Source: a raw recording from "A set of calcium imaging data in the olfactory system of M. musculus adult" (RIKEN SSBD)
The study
Two-photon GCaMP imaging of the living adult mouse olfactory system (sensory neurons, their axon terminals in glomeruli, mitral/tufted cells), comparing activity during nasal airflow and during odors at several dilutions.

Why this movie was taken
It is one trial of a concentration series with ethyl hexanoate, amyl acetate (1:100 and 1:2700 among the dilutions) and a no-odor blank. Here the odor is ethyl hexanoate 1:100 (inferred from the file label). The mouse is tracheotomized, with artificial sniffing at one cycle per 0.6 s (inferred). GCaMP3 reports calcium in olfactory bulb mitral/tufted cells, probably dendrites in glomeruli (inferred). Both panels show the same 509 x 24 µm strip, 0.66 µm per pixel. Top: fluorescence in gray, lightly smoothed. Bottom: dF/F against the mean of 48-53 s, blurred by 4 µm: black no change, red +30%, yellow +80%, white +150% or more, blue -25%, cyan -50%. 207 frames, 0.106 s apart, each the mean of 3 scans, cover 48.0-69.8 s of a 73 s recording; no clock is printed. Odor onset is not recorded; about 55 s is inferred from other trials sampled in this series, and the offset is unknown. Motion, bleaching and detector offset are not corrected, so drift can mimic signal.

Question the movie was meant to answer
Does mitral/tufted cell calcium change during the odor trial, and if so where, when, in which direction, and with any relation to the sniff cycle?

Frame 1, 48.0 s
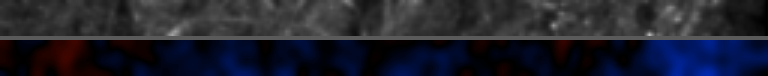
The strip crosses the olfactory bulb's input layer, where mitral and tufted cells probably spread their dendritic tufts inside glomeruli. GCaMP3 fills these cells, and the textured neuropil is broken by darker gaps that may be glomerular borders or vessels. Each glomerulus collects axons from sensory neurons that share one odorant receptor. Those axons release glutamate onto the tufts, while periglomerular and other local interneurons limit the response, so an odor can excite some glomeruli and suppress others. In other work, sensory neurons also respond to airflow itself, partly through mechanosensitivity, so artificial sniffing can drive rhythmic mitral/tufted activity without odor. The trial asks what ethyl hexanoate adds to, or takes away from, that drive.

The odor has presumably not yet arrived, and most of the strip lies near its resting calcium level. The exception is the neuropil with bright puncta near one end, which sits up to about 25% below its own 48-53 s mean, while a small patch near the opposite end is slightly above its mean. Calcium in the low region must therefore be higher at other moments of the baseline, so it may be in the trough of a sniff-driven cycle. One frame cannot separate that from spontaneous fluctuation, noise or tissue movement.

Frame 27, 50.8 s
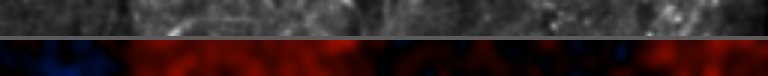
Before the presumed odor onset, mitral/tufted dendrites are already rising and falling in calcium with the sniff, each neuropil territory on its own schedule. The broad territory between two dark gaps runs above its mean at 48.4 and 49.0 s, below it at 49.4 and 49.8 s, and up again by 50.8 s. Folded onto the inferred 0.6 s cycle, the high and low moments fall at consistent phases. The bright-puncta neuropil follows with its own timing and the largest swings, about 10% either way: low at 48.0 and 49.8 s, high at 49.0 and 50.8 s, which supports the earlier trough reading. The dim end territory cycles weakly and peaks about 0.13 s after the broad one, nearly a quarter of a sniff later. The stretch between the broad and puncta territories cycles in step with the broad territory, but at only a quarter to half its size.

Changes that stop near the gaps, with different timing in neighbours and structures staying in place, argue against simple tissue movement. Probably each territory is a glomerulus, with airflow-driven receptor input and local inhibition setting its phase.

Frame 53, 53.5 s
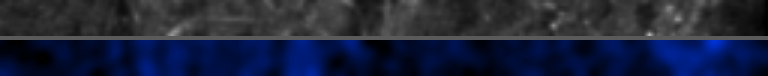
Mitral/tufted dendrites keep cycling with airflow, and no odor response has appeared, as expected before about 55 s. Folded on the inferred 0.6 s sniff, the broad territory repeats its order: calcium is high at 50.8, 52.6 and 53.1 s, low at 51.2, 51.7 and 53.5 s, and near its mean at 52.1 s. The bright-puncta neuropil was already above its mean at 51.2 s while the broad territory was still low, so it probably rises about a tenth of a second earlier in the cycle. Glomeruli could differ this way in how fast their receptor neurons respond to airflow or in how strongly local interneurons delay them.

At 53.5 s nearly the whole strip is low, including the middle stretch, which shares the broad territory's trough, and the later-peaking dim end. The main territories are in their expected trough, but the dim end was near its mean at a similar phase at 51.7 s. A shared dip in activity or slight focus drift could add to it. It is too early to call odor suppression.

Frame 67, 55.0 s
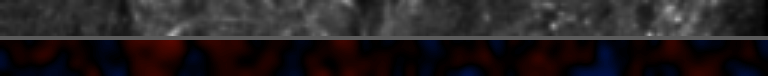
Mitral/tufted dendrites are still following the sniff, and the odor has not visibly changed their calcium by 55.0 s. The strip-wide low at 53.5 s was brief: the broad territory is above its mean by 53.7 s, low at 54.0 s, mildly high at 54.5 s, low at 54.8 s and patchily high at 55.0 s, as its 0.6 s rhythm predicts. Such quick recovery argues against slow focus drift or the start of odor suppression.

The bright-puncta neuropil keeps its lead, already high at 54.2 s while the broad territory is near its mean, and slightly low at 54.5 s while that territory is still raised. The dim end is slightly up at 54.0 s, low at 54.2 s and up at 54.5 s, so it keeps its lag behind the broad territory. Staggered receptor input and local inhibition could produce this sequence. Sniff-locked movement in depth could add to swings this fast for GCaMP3, but would not easily explain the staggered timing.

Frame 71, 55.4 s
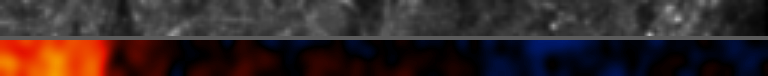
Mitral/tufted dendrites in the dim end territory have begun what is probably the trial's odor response. Their calcium is only slightly above its mean from 55.1 to 55.3 s, then jumps by 55.4 s to roughly 35-55% above it, far beyond any earlier sniff-locked swing. The timing fits the inferred odor onset near 55 s. Ethyl hexanoate probably activates receptor neurons converging on this glomerulus. Their glutamate would depolarize the tufts, opening calcium channels and NMDA receptors within a single sniff.

The rise fills the territory and stops at the dark gap, which supports that gap as a glomerular border. Structures stay in place as the neuropil brightens, arguing against movement.

The other territories dip at 55.2-55.3 s, much as in earlier sniffs, and the broad one recovers by 55.4 s. Part of the neuropil around the bright puncta stays slightly low, so its lead is not clear in this cycle; one sniff cannot establish suppression.

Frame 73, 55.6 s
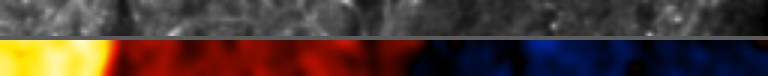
Calcium in the dim end glomerulus keeps climbing, but more slowly. It jumps from about 45% above its mean at 55.4 s to roughly 85% by 55.5 s, then gains less, reaching about 100% by 55.6 s. Filaments and puncta within it brighten in place, as expected if mitral/tufted tufts are being excited together. The slowing may mean that receptor input from this sniff is near its peak, though GCaMP3 lags the underlying calcium.

The broad territory also rises, by about 15-20%, and the elevation reaches just past its second dark gap. This is its expected high phase, so airflow could explain it; ethyl hexanoate may add to it.

The puncta territory shows only faint, patchy recovery at 55.5 s and is low again at 55.6 s, a phase at which it was high at 49.0 and 50.8 s. The neighbouring middle stretch is low too, by up to about 8%, and misses the peak its rhythm predicts. Interneurons driven by the active glomeruli may be suppressing these dendrites, or their receptor input may have weakened, but a single weak cycle remains possible.

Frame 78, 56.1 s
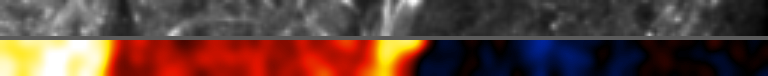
A second glomerulus has probably joined the odor response. Mitral/tufted filaments just past the second dark gap creep from about 10% to 20% above their mean between 55.6 and 55.8 s, then climb steeply to roughly 80% by 56.1 s. The creep starts only about 0.2 s after the dim end glomerulus, but the steep rise comes about half a second, or one sniff, after it, so their receptors may be less sensitive to ethyl hexanoate or their tufts more strongly inhibited at first. The rise stops sharply at the middle stretch, making this strip a separate unit rather than part of the broad territory.

The dim end glomerulus plateaus near 100% until 55.8 s, then steps to about 125%, with patches near 150%. Each sniff seems to add calcium before the last signal decays, helped by slow GCaMP3. The broad territory still cycles, but its 55.8 s trough stays at or above its mean, hinting at added odor drive.

The puncta territory dips at 55.7-55.8 s and recovers above its mean at 56.0 s, weakening the suppression I suggested there. Part of the middle stretch stays about 8% low with little of its weak rhythm left; the blank trial shows no such dip, so odor-evoked suppression is likely there.

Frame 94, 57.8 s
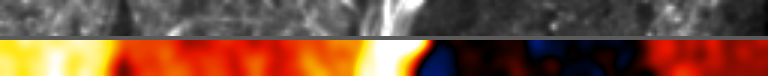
Ethyl hexanoate now appears to excite the broad territory as well. Its mitral/tufted dendrites fall to about 10-15% above their mean at 56.5 s, recover by 56.7 s, then step to roughly 40-50% by 57.0 s and stay near there, with only shallow dips. Sustained odor drive, with slow GCaMP3 decay, probably fills in the sniff rhythm. The side nearest the bright filaments rises most, to about 65%, though scattered light from them may contribute.

Those filaments overtake the first responder, reaching about 125% at 56.7 s and nearing 150% from 57.0 s. The dim end glomerulus swings between about 100% and 125% with the sniff, without climbing further, perhaps through receptor adaptation or local inhibition.

The puncta territory keeps cycling: low at 56.5 and 57.0 s, high at 56.7 and 57.3 s, and up to about 25% at 57.8 s. These growing peaks argue against sustained suppression there. Part of the middle stretch instead stays 5-10% below its mean until about 57.6 s, nearly losing its sniff rhythm, then returns to its mean. A patch beside the filaments is also slightly low and flat. The blank keeps its rhythm in both places, so the odor is probably reducing receptor input or adding inhibition there.

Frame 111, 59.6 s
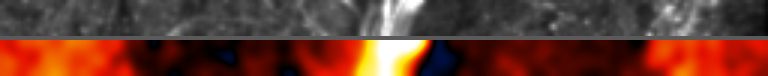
Odor-driven calcium is now fading in two glomeruli while it persists in a third. Mitral/tufted dendrites at the dim end fall steadily from about 110% above their mean at 57.8 s to roughly 40% by 59.6 s. The broad territory drops from about 35-40% to near its mean, leaving some elevation beside the bright filaments. It still falls between 59.0 and 59.6 s, the same point in the inferred sniff, so this is more than a trough. The odor is probably still arriving, because the same dim end glomerulus keeps responding to each sniff until about 61.5 s in the trial at 1:2700. Receptor adaptation or local inhibition is therefore more likely than clearing; in other work, glutamate input to mitral/tufted tufts often adapts more at higher odor concentration (PMC8059884).

The filaments stay at or near 150%, where the dF/F display saturates, but their fluorescence begins to ease after about 59 s. They answer 1:2700 much less than the dim end does, so longer-lasting drive explains their persistence better than higher sensitivity.

The puncta territory cycles strongly: low at 58.2, 58.8 and 59.3 s, near 35% at 58.5, 59.0 and 59.6 s. Its later troughs stay above the mean, so airflow-locked input persists on a raised baseline. The middle stretch starts to cycle above its mean, peaking near 10-13% at 59.1 and 59.6 s, while the patch beside the filaments remains low.

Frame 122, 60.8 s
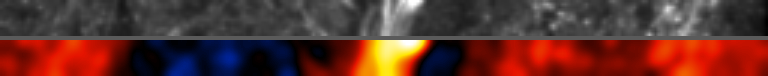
The middle stretch, only weakly driven by airflow before the odor, now shows a strong sniff-locked response. Its mitral/tufted dendrites fall to near their mean at 60.1 s, jump to roughly 25-45% by 60.3-60.4 s, dip at 60.6 s and recover by 60.8 s, close to the 0.6 s cycle. Its timing in the sniff matches its weak pre-odor rhythm, so existing airflow-locked input has probably been strengthened or released. Fading inhibition from neighbouring glomeruli could do this, though delayed odor excitation is also possible. The patch beside the filaments stays low.

Excitation wanes elsewhere. The filaments finally leave display saturation across much of their area by 60.8 s, and the dim end glomerulus drops to about 25-30%. The broad territory falls below its mean from 60.3 s, averaging about 5% low with patches near -15%, without a clear high phase; its side beside the filaments stays slightly raised. Compared with 59.6 s, at the same inferred sniff phase, it is clearly lower. At 1:2700 this territory is below its mean through most of the odor, so ethyl hexanoate may suppress it once stronger excitation adapts. Bleaching alone would not lower it while the middle stretch rises.

The puncta territory remains above its mean, swinging between about 20% and 35%.

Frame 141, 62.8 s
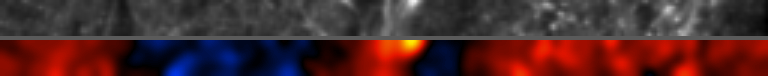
The odor response is draining from its strongest glomerulus, while the broad territory stays suppressed. Mitral/tufted filaments fall from about 100% above their mean to roughly 30-40% by 62.8 s; a bright knot at one edge lasts longest, near 80-90%. The fall is stepped, with a partial recovery from about 40% to 57% between 62.1 and 62.3 s, so sniff-locked input shows again as the signal comes down. This takes about 2 s, slower than a single GCaMP3 transient would usually decay, so receptor drive is probably tapering rather than stopping abruptly. The dim end glomerulus slips to about 15-20%.

The broad territory stays on average about 5% below its mean, with patches 10-15% below, and shows no high phase at 62.2 or 62.8 s, when its earlier rhythm predicts one. Its swings have shrunk to about a third of their pre-odor size. Ethyl hexanoate, through inhibition or receptor adaptation, may thus be masking its airflow response.

The middle stretch repeats its cycle, low at 61.8 and 62.5 s and near 25% at 62.2 and 62.8 s. The puncta territory is raised at 62.5 s during that trough, so the two keep separate timing. The low patch beside the filaments does not recover as they fade, which weakens any lateral inhibition from them as its cause.

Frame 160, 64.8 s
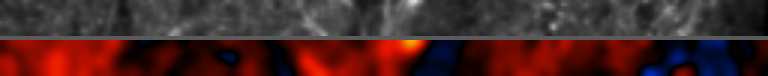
The broad territory is coming out of its suppression. Its mitral/tufted dendrites stay about 5-10% below their mean through 63.5 s, lift in patches by 63.9 s and hover around the mean from 64.2 s. The side nearest the filaments climbs highest, to about 15-20% with streaks near 30%. Inhibition is probably wearing off, or receptor neurons recovering, though no clear sniff rhythm has returned and slight focus change could contribute.

The filaments briefly reverse their decline: from about 25% at 63.3 s they climb to nearly 50% by 63.7 s, their bright knot to about 110%, before fading again to about 25% and 65% by 64.8 s. Residual odor or renewed airflow drive could explain this late rise. The dim end glomerulus stops falling, staying around 12-20%.

The middle stretch keeps its rhythm, low at 63.1 and 64.2 s, high at 63.9 and 64.5 s. The patch beside the filaments peaks slightly above its mean at 63.8-63.9 s and dips between sniffs, as its weak airflow rhythm returns.

The puncta territory loses its raised baseline. At matching sniff phases it falls from about 10% above its mean at 64.2 s to about 3% below at 64.8 s, suggesting its odor-related excitation is ending.

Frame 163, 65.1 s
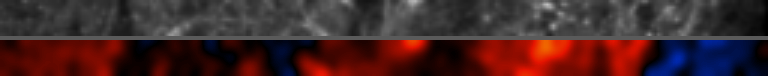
The middle stretch gives another strong sniff-locked response, while the odor responses elsewhere keep fading. Its mitral/tufted dendrites change little by 64.9 s, then climb from about 15% above their mean around the puncta cluster to 25-30% there by 65.1 s, with the brightest spots near 50%. That timing repeats the high phases at 63.9 and 64.5 s, and the peak is no larger than those near 61 and 63.9 s, so this airflow response has been strong and steady for about four seconds. Less inhibition or stronger dendritic responses could sustain it. The patch beside the filaments rises slightly above its mean a little earlier, by 64.9 s.

The puncta territory touches its mean only briefly at 64.9 s, slightly before its earlier rhythm predicts a peak, then falls to about 8% below by 65.1 s. Suppression or receptor adaptation could blunt its airflow drive. Structures stay in place and the sharp border separates opposite changes, so sideways movement is an unlikely cause.

The filaments' knot drops to about 40%, the dim end glomerulus eases to about 12%, and the broad territory stays near its mean.

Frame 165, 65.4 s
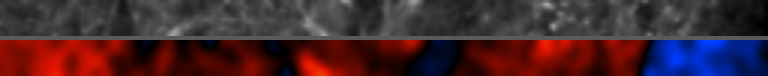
Mitral/tufted dendrites on either side of the strip are again moving in opposite directions within one sniff, as they sometimes did before the odor. Calcium in the puncta territory deepens from about 8% below its mean to roughly 16-18% below by 65.3-65.4 s, then slows there. Its phase matches the trough at 48.0 s, but it is somewhat deeper than the 10-15% troughs before the odor. With the missing peak before it, this points to a lowered baseline; weak airflow drive or residual inhibition could explain both.

The middle stretch starts its expected decline, its brightest spots falling from near 50% to about 35%, and the patch beside the filaments dips with it to slightly below its mean. The dim end glomerulus instead climbs from about 12% to 20%, roughly a tenth of a second later than its pre-odor phase, so its sniff rhythm is probably growing again on a still-raised baseline.

The filaments' knot fades further, to about 25%, and the broad territory stays slightly above its mean.

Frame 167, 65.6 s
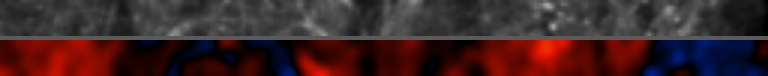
Mitral/tufted dendrites in the puncta territory are recovering from their trough, but airflow drive there still looks weak. Their calcium rises quickly from about 18% to 9% below its mean by 65.5 s, then more slowly to 5% below by 65.6 s, with only a small spot reaching the mean. At similar inferred sniff phases (54.2 and 59.6 s) this territory was above its mean, so a second blunted peak favours residual inhibition or receptor adaptation. Slow drift could also lower the baseline.

The middle stretch completes another sniff cycle: it dips to about 10-20% above its mean at 65.5 s and climbs toward 20-35% by 65.6 s, with the patch beside the filaments lifting from slightly low to just above its mean. Local input to these dendrites thus remains rhythmic.

The filaments' knot fades to about 10-15%, so its odor response is nearly spent. The dim end glomerulus eases slightly from about 20%, and the broad territory's faint, patchy dip is too small to interpret.

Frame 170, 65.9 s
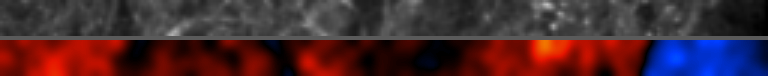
Mitral/tufted dendrites in the puncta territory fall into their next sniff trough without having reached their mean, another cycle with a blunted peak. Calcium slips from about 5% below its mean at 65.6 s to 9% below by 65.7 s, then drops faster to roughly 20% below at 65.9 s, about 0.6 s after the last trough and at least as deep. The rhythm survives on a lowered baseline, so airflow input still arrives but is probably weakened by inhibition or receptor adaptation. Dendrites dim in place, though slow focus drift could contribute.

The middle stretch peaks again on schedule at 65.7-65.8 s, its brightest puncta reaching 50-60%, then starts to ease. Its strong airflow response is thus repeatable.

The broad territory lifts from near its mean at 65.7 s to about 8% above by 65.9 s. It rises when its pre-odor rhythm would already have peaked, so airflow drive may be returning with a delay. The dim end glomerulus climbs again to about 20%, one cycle after its last rise, supporting its growing rhythm.

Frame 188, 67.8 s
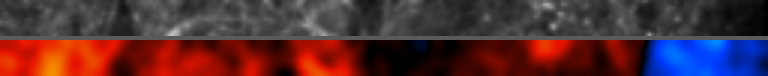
Airflow is regaining control of the mitral/tufted dendrites across most of the strip. Dim end calcium peaks at 66.6, 67.2 and 67.8 s with dips between. Compared with 65.4 s, four inferred sniffs earlier, its peak has grown from about 20% to 35-40%, probably because receptor neurons or local circuits are recovering after the odor.

The broad territory now alternates too, from its mean at 66.8 s to about 17% above by 67.8 s, strengthening the case for returning airflow drive. Its peaks come about 0.2 s later in the sniff than before the odor, a third of a cycle; in the blank trial its timing holds steady throughout. The odor may thus have left slower receptor input or altered local inhibition. The part beside the second gap rises most, to about 25-30%, while the filaments beyond that gap stay within about 5% of their mean, their odor response over.

The puncta territory keeps its rhythm, roughly opposite to the dim end, but sinks further, with troughs near 25-28% below its mean and recoveries only to about 16% below. Continued inhibition or weaker receptor input could explain this, though slow drift or bleaching could contribute. The middle stretch keeps cycling: its brightest puncta still reach about 55% at 67.5 s.

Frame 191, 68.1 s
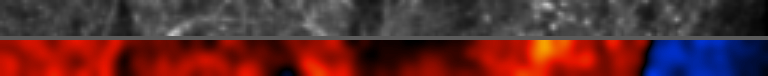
Mitral/tufted dendrites across the strip pass through one sniff in sequence. As the dim end glomerulus leaves its peak, falling from about 35-40% to 23% above its mean, the puncta territory recovers quickly from about 27% below its mean to 11% below by 68.0 s, then slips slightly. Most of the middle stretch rises last: little changed at 67.9 s, the brightest of its puncta cluster reaches about 60% by 68.1 s, 0.6 s after its 67.5 s peak. More of the surrounding neuropil joins in, and the patch beside the filaments rises to about 10% above its mean.

The puncta territory and middle stretch therefore overlap in their rise, with the puncta territory leading by roughly a tenth of a second. Staggered airflow input and local inhibition probably set this order. The puncta peak still falls short of the mean, so its lowered baseline persists, though drift or bleaching may contribute. The filaments stay near their mean, while the broad territory, including its raised part beside the second gap, changes too little to show a cycle.

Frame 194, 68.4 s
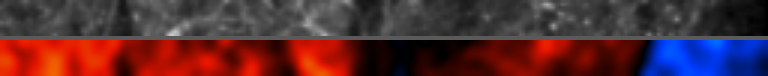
Mitral/tufted dendrites turn over to the next phase of the sniff: the middle stretch and puncta territory lose calcium while the dim end glomerulus gains it. The brightest of the middle stretch's puncta cluster fall from about 60% above their mean to 30%, the surroundings fade further, and the patch beside the filaments slips back toward its mean. Receptor input there has probably paused between airflow pulses, letting calcium be cleared.

The puncta territory drops from about 15% to 23% below its mean, completing another blunted peak. Calcium in the dim end rises from about 21-23% to 33%, 0.6 s after its 67.8 s peak, so its recovered rhythm persists.

The broad territory lifts to about 22% by 68.2-68.3 s, then eases as the dim end peaks. This modest swing supports returning airflow drive and the dim end's lag. Its part beside the second gap stays highest, near 30%, while the filaments beyond the gap remain at about their mean.

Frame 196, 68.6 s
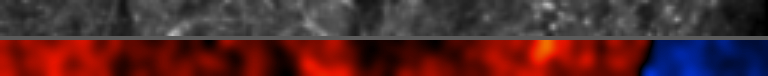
The next airflow pulse is reaching the puncta territory and middle stretch, while mitral/tufted dendrites elsewhere lose calcium, one inferred sniff after the same exchange at 67.8-68.0 s. The puncta territory moves first: its calcium recovers from about 23% below its mean to 15% below by 68.5 s, then gains only a little, to 12% below, by 68.6 s. The middle stretch barely rises at first, then the brightest of its puncta cluster climb from about 30% to 50% above their mean as the surrounding neuropil joins in. This repeats the puncta territory's lead of about a tenth of a second, which differences in receptor input or local inhibition could set.

The dim end glomerulus holds near its peak until 68.5 s before dropping to about 20%, while the broad territory declines steadily to about 10%, again consistent with the dim end's lag. The part of the broad territory beside the second gap falls with it, from about 30% to 22%, a sniff-linked swing. The filaments beyond the gap stay within about 5% of their mean. The puncta territory's recovery is again slowing below the mean, so its lowered baseline persists; drift or bleaching remains possible.

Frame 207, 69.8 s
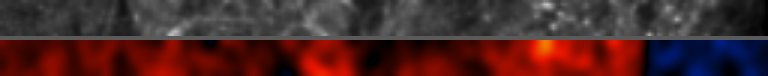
Mitral/tufted dendrites end the sampled record still locked to airflow, with altered baselines and response sizes. Calcium in the puncta territory falls to troughs about 24% below its mean near 69.0 and 69.6 s, recovering between them. The last recovery is the fullest, to about 7% below by 69.8 s, so inhibition may be easing or receptor input recovering. The blank trial shows no such sunken baseline, which makes bleaching an unlikely cause, though slight focus drift remains possible. The brightest of the middle stretch's puncta cluster peak near 55-60% at 68.8 and 69.4 s, keeping their enlarged airflow response.

The dim end glomerulus reaches about 25% at 69.1 s but only 18% at 69.6 s, so its recovery is not steady. The broad territory stays near 17-19% from 69.1 to 69.4 s, with only a shallow dip near 69.2 s, so its restored rhythm is less certain than I suggested. Its part beside the second gap stays highest, easing from about 30% to 20%, while the filaments beyond the gap keep only small swings, up to about 9%.

Ethyl hexanoate thus probably excited several glomeruli in turn, and left local airflow responses changed to the end of the record, about eight seconds after the odor probably stopped.

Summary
Mitral/tufted dendrites probably receive glutamate from sensory axons inside glomeruli, while local interneurons shape each response. From 48 to 55 s, all territories but the filaments cycled clearly with the inferred 0.6 s sniff, each with its own timing; the middle stretch and dim end did so weakly. At 55.4 s the dim end glomerulus jumped about 45% above its mean, later reaching 125%. Filaments past the second gap crept up from 55.6 s, climbed steeply by 56.1 s and neared 150% from 57.0 s; the broad territory rose to 40-50%. Part of the middle stretch meanwhile sat 5-10% low, nearly without rhythm. The puncta territory kept cycling on a raised baseline from about 57.8 s. Calcium fell in the dim end and broad territory by 59.6 s and in the filaments from about 60 s, with a brief rebound at 63.7 s. The broad territory averaged 5-10% below its mean until about 63.5 s. The middle stretch began cycling above its mean near 59 s and strongly from 60.3 s, while the puncta territory sank below its mean from 64.7 s. Staggered rhythms persisted to 69.8 s, the broad territory's about 0.2 s later in the sniff than before.

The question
Largely answered. Mitral/tufted calcium does change: it rises strongly in the dim end (55.4-55.6 s), then in the filaments (56.0-57.0 s), and moderately in the broad (57.0 s) and puncta territories (57.8 s). It falls slightly in part of the middle stretch (55.3-57.6 s), later in the broad territory (60.3-63.5 s) and the puncta territory (64.7-69.8 s). Sniff-related cycling precedes the odor, is flattened in strongly excited or suppressed territories, and persists or grows elsewhere. The blank trial keeps steady cycling with none of these large changes, and ethyl hexanoate at 1:2700 excites the dim end at the same time, so the early rises are very probably odor responses. In that trial the response ends near 61.5 s, which suggests when the odor stops. Valve times are not recorded and this is one trial; sniff phase is inferred, and slow decreases could include focus drift.

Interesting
First, the middle stretch grows from a weak sniff rhythm to one two to three times larger at unchanged phase, lasting at least nine seconds. It is first suppressed, and amyl acetate excites it strongly in other trials, so it is probably a glomerulus tuned to that odor. Released inhibition, stronger dendritic responses or residual odor could explain the growth. It is absent in the blank and at 1:2700, so it may need the high concentration; repeat the trial, track odor concentration and block GABA receptors locally.

Second, the filaments' steep rise comes about one sniff after the dim end's, but they respond longer. At 1:2700 the dim end exceeds 100% while the filaments reach only about 30-55%, so lower sensitivity probably accounts for the delay. The dim end is then the faster to fade at 1:100 but is sustained at 1:2700, as expected if sensitive input adapts at high concentration; glutamate input to these tufts can behave this way (PMC8059884). Image receptor axons and mitral/tufted dendrites together across dilutions.

Third, the broad territory's excitation gives way to suppression and a delayed rhythm, while the puncta territory keeps cycling on a lowered baseline. The blank's timing does not shift. Inhibition or receptor adaptation could cause this; in other work most suppression of mitral/tufted calcium accompanied reduced glutamate input rather than lateral inhibition (PMC8059884). I am fairly confident of the changes, not of the cause. Record glutamate and calcium together, with a calcium-insensitive reference label to exclude drift.

